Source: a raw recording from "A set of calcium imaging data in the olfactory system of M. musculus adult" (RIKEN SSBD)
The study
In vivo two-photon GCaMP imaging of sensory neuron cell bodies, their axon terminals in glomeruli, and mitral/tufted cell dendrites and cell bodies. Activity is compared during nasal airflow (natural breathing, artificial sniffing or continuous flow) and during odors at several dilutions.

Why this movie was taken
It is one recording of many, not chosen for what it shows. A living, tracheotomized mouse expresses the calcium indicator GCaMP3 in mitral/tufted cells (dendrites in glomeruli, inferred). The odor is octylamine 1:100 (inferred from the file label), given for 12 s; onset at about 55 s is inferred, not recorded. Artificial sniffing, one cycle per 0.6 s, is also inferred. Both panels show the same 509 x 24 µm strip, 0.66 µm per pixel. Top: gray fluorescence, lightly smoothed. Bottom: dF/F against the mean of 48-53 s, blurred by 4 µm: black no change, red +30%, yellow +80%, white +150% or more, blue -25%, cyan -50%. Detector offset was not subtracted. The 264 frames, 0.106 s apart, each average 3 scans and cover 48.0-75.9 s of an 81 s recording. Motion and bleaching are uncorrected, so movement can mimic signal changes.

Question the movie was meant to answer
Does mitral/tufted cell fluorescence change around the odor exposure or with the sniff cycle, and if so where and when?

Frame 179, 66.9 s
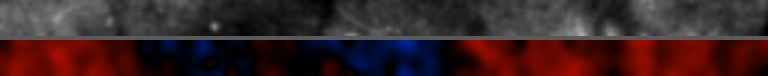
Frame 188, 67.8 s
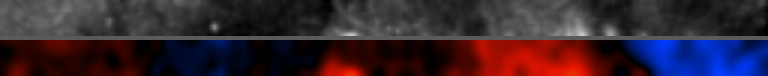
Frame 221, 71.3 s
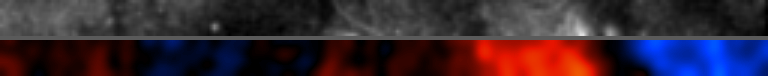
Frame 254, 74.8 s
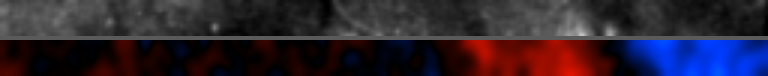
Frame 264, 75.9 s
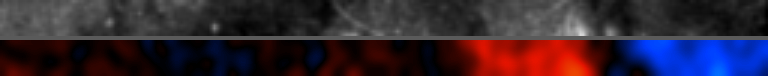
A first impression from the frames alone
A glomerulus strongly excited by odor goes abruptly silent at the inferred odor end, falls well below its pre-odor level and loses its airflow-like pulse. Mitral/tufted calcium here falls from a trough of about +11-13% at 66.9 s to below reference across most of the patch by 67.1 s. It reaches about 20% below by 67.8 s and stays there to 75.9 s with no visible pulse. Before odor its troughs were only 7-9% below reference, so ongoing calcium has been lost as well as the odor burst. Detector offset is still in the signal, so the true fractional loss is larger, implying high tonic activity beforehand. My notes record the same drop in three other recordings of this field, which argues against chance focus drift. An undershoot within about 0.2 s suggests an active shut-off or sudden loss of glutamate release. Eight seconds without recovery suggests persistent inhibition, depressed sensory terminals, or receptor neurons left adapted or blocked by the amine.

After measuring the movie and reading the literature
After the odor, one glomerulus ignores the sniffs
In four of four recordings of the same spot in one mouse's smell center, a patch of nerve-cell branches that normally flickers about once per artificial sniff was excited by an amine odor, then lost nearly all of that flicker and stayed dimmer than before for at least 8 seconds after the odor, while a neighboring patch flickered at the sniff rate.

What could not be tested comes first. There is no blank-air trial, airflow trace, axon or glutamate recording, and the evidence is one glomerulus in one mouse with one odor. The cause is therefore inferred; the loss itself is seen in four of four recordings.

Before odor, mitral/tufted dendrites in the right-hand glomerulus (E) pulse at the artificial sniff period with an amplitude near 7%. Octylamine excites E strongly, and it keeps pulsing until the last odor-locked peak, 11.55-11.66 s after onset in all four trials. Calcium then falls to -19 to -22% in the main movie, outside its pre-odor range of -9 to +9%, and stays there. The sniff pulse drops to 1-3% of its pre-odor size in both display panels. It is not perfectly silent: one sub-patch keeps 6.8% in one trial, slightly above the noise maximum. Landmarks do not move, the level is back at the next recording, and frame averaging or excerpting cannot remove a six-frame rhythm.

The first interpretation needs correcting. The fall takes about 1.5 s to reach 90% of plateau, at rates overlapping those between sniffs during odor, so no active shut-off is needed. A missing next pulse would do. Losing the pulses can also explain the whole undershoot, although up to about half could be tonic.

The rhythm did not stop. Neighbor C, nearly flat before odor, gains a 1.0-1.5% pulse at 1.66-1.67 Hz with a stable phase in four of four trials, and spill from D or motion does not explain it. One result goes against a simple account: D keeps only 23-43% of its pulse, and its phase slips from near zero to 91-134 degrees in every trial. Airflow strength may have changed, or D's response may have.

Adapted receptor neurons, still driven by strong odor but not by weak airflow, are my favored cause (0.45). Circuit inhibition starting at offset (0.3) is close behind; depressed terminals and residual amine remain possible. Receptor-axon imaging with recorded airflow would decide.

Nearest opened paper: PMC13066794 reports suppression of odor-excited mitral/tufted glomeruli after offset. PMC13116878 shows that airflow supports basal glomerular activity. What remains as new is the sniff-resolved loss of the pulse in one glomerulus beside a neighbor that gains one. The probable source paper could not be opened and may already show it.

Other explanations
1. Circuit inhibition or afterhyperpolarization of mitral/tufted cells, about 0.3. For: C and D rise as E falls, as in the on/off inversion of PMC13066794, whose authors argue sensory inhibition is unlikely to be the sole cause. Against: it must allow full-size odor pulses until the last sniff, then remove over 93% of the pulse for 8 s. Not excluded.
2. Depression of sensory terminals, about 0.1. Against: late-odor pulses were larger than pre-odor ones (10.9% vs 6.8%). A depressed terminal could still pass strong drive but not weak drive, so not excluded.
3. Residual amine acting as blocker or receptor inhibitor, about 0.1. For: long persistence. Against: strong response until the end. Untestable with one odor.
4. Airflow stopped or changed at the valve switch, about 0.05 as sole cause. Against a full stop: C's pulse at the sniff rate, fixed phase, 4 of 4. For a change in flow: D is weaker (23-43% of pre-odor) and its phase slips, and A, C and D all differ in phase from before odor. Weaker flow affecting E most is not excluded.
5. Focus shift, motion, bleaching, below 0.02: time-locked in 4 of 4, landmarks stable, level back at the next recording.
6. Active rapid shut-off (first reader): not needed.

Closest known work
PMC13066794 (Moss et al. 2026; opened, passages read): nearest. Same: two-photon calcium in mitral/tufted glomerular dendrites of mouse; odor-excited glomeruli are suppressed after offset while others become active, for seconds or longer. Differs: awake, GCaMP6f, 5 s odor, many glomeruli; no sniff-resolved loss of a pulse in the passages read. Left as new: only the sniff-resolved loss, seen in one glomerulus.
PMC13116878 (opened, passages): basal glomerular activity depends partly on airflow and sensory spiking; nostril plugging lowers it. No sniff-resolved post-odor loss in passages read.
PMC8059884 (opened, passages): mitral/tufted suppression nearly always comes with glutamate suppression; mainly during odor.
PMC4585128 (opened, passages): 30 s odor reduces later odor responses for minutes, attributed to the periphery; tests odor responses, not airflow.
PMC6597857 (opened, passages): artificial inhalation; phasic suppression with clean-air inhalation.
PMC3610170 (opened, passages): offset responses can reflect changed sniffing; here sniffing is artificial (inferred).
Patterson et al. 2013: only cited; not found, unread.

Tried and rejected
In-plane motion, spot dimming, bleaching: rejected (level restored each trial).
Display or colour artefact: rejected; the gray panel, scaled separately, gives the same level fall and pulse ratios.
Averaging or excerpting: averaging 3 scans to 0.106 s leaves about six frames per sniff and acts equally before and after, so it cannot remove the pulse. The 4 um blur could not either, because the gray panel agrees. The excerpt ends at 75.9 s, so recovery time is unknown. A display black level can exaggerate gray losses, and unsubtracted offset shrinks dF/F.
Stopped sniffing: rejected as a full stop; changed flow not rejected.
Spill of D into C and motion at C: rejected.
Constant delay of D, stated in my first draft: withdrawn; D's phase slips.
Total silence: narrowed; a residual up to 3% (6.8% in one sub-patch) remains possible.
Separate tonic loss: not required, not excluded. The deconvolution's zero is set by the post-odor plateau and is therefore assumed.

